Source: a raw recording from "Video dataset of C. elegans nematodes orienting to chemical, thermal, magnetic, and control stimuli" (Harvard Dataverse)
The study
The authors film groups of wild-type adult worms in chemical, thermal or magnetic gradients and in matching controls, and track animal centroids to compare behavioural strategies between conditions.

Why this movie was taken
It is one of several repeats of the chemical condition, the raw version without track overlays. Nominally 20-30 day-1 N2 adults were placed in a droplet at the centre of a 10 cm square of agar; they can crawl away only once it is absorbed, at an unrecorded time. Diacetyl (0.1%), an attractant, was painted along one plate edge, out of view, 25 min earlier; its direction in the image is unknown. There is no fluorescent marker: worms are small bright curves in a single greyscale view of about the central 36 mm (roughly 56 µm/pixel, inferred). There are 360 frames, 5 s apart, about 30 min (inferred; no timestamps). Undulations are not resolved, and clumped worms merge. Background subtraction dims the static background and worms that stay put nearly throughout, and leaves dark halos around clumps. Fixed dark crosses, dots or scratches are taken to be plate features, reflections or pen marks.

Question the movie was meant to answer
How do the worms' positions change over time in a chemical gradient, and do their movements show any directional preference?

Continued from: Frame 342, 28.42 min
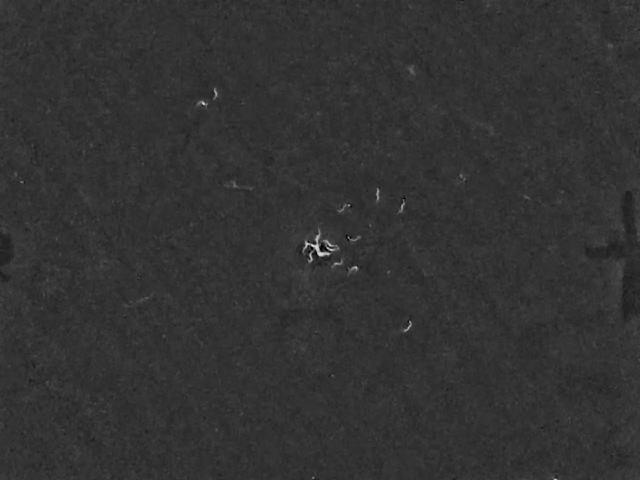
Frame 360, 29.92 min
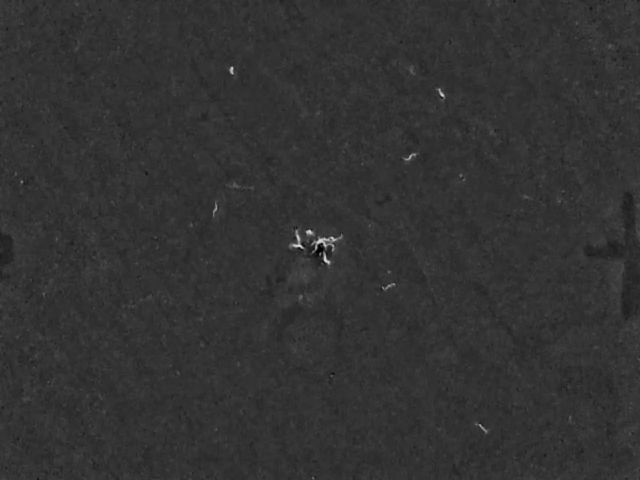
The worms at the release site are still cycling between capture and release, while the free animals steer independently. The branched knot tightened, closed into a ring by 29.67 min, then split into a crossed pair beside a larger tangle. A residual film or local search could sustain this.

The longest new outward journey is that of the worm last seen about 6.5 mm out, which has curved away to over 13 mm. Of the two distant neighbours, one crawled some 13 mm along a bowed course at roughly 0.15-0.2 mm/s, slowing only briefly as it redirected; the other drifted under 2 mm and now looks compact, so their meeting probably was chance. Nearer in, a worm about 5 mm out curled into a loop, possibly an omega turn, then moved outward, while a companion apparently crawled back toward the group.

The one-sided cluster has dissolved: one new escapee is about 6 mm out on the opposite side. Six free worms now occupy several sectors with diverging headings. Individual runs and turns are compatible with AWA guidance, but piecemeal release and losses across the border leave no demonstrable group preference by the end.

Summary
Worms can climb an odour gradient once they can crawl. In other work, AWA senses diacetyl through ODR-10 and suppresses turns while active, and AWC-ON responds to odour removal and promotes them (PMC6054637). Here, restraint at the release site dominated. Until about 5.8 min the worms bent in and out of a compact clump about 1-1.5 mm across, and none got free. Residual liquid and tangling probably held them, although no droplet edge was visible. From 5.83 min single bodies detached, but many rejoined. The first long departure came between 11.3 and 13.25 min, in runs of about 0.17-0.19 mm/s around a 25 s slow spell, so that worm had good traction. Two more left by 19.9 min, starting along one shared line. After 22.5 min the group repeatedly broke into separate bodies and regathered, as more worms crawled away. Free animals mixed runs of about 0.15-0.2 mm/s with roughly 90° turns, reversals of course and probable omega turns; some came back. By 29.92 min six free worms lay in several sectors around a still-tangled remnant.

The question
The movie answers it partly. Positions changed from one clump (0.00-5.75 min), through partial escapes and one long departure (5.83-17.00), to slow, piecemeal scattering (19.92-29.92). It shows no demonstrable shared directional preference. Hints came and went: a mostly one-sided exit at 9.50 min, a favoured sector at 19.92, a shared heading at 27.50 and a one-sided cluster at 28.42. Opposing departures (22.50, 23.25) and the final spread (29.92) undid them. Eight outward crossings of an 8 mm circle were only loosely grouped, no more than chance could give (Rayleigh p about 0.2), and crossings in a no-stimulus movie were grouped about as strongly. This does not show that chemotaxis was absent. Few worms travelled, some crossed the border, and the odour direction is unknown.

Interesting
1. The group repeatedly opened and regathered (20.3-22.5, 23.8-24.84, 28.42-29.92 min). A residual film may recapture worms, or they may turn back. A no-stimulus movie shows a similar long-lasting clump that opens and regathers, so diacetyl is not needed. I am confident of the cycling, unsure of its cause. Imaging the liquid's edge at high magnification, or blotting the droplet, would separate these.

2. Some free worms crawled back from about 3-5 mm (25.8, 27.09, 28.9 min), too far for liquid to pull them. This could be local search, or attraction to the group or release spot. Apparent returns from that far and farther also occur without odour. Return is fairly certain, though identities were inferred; motive is a guess. Compare single worms with groups, and AWC-ablated worms with intact ones, without odour.

3. Free worms alternated straight runs with sharp reorientations (23.25, 24.84, 28.42 min). Falling odour may trigger the turns, or they may be spontaneous; long confinement in odour might also have adapted AWA. The alternation is clear, the odour link weak. Track identified worms with known odour direction, and compare *odr-10* mutants, odour-free plates and promptly released worms.

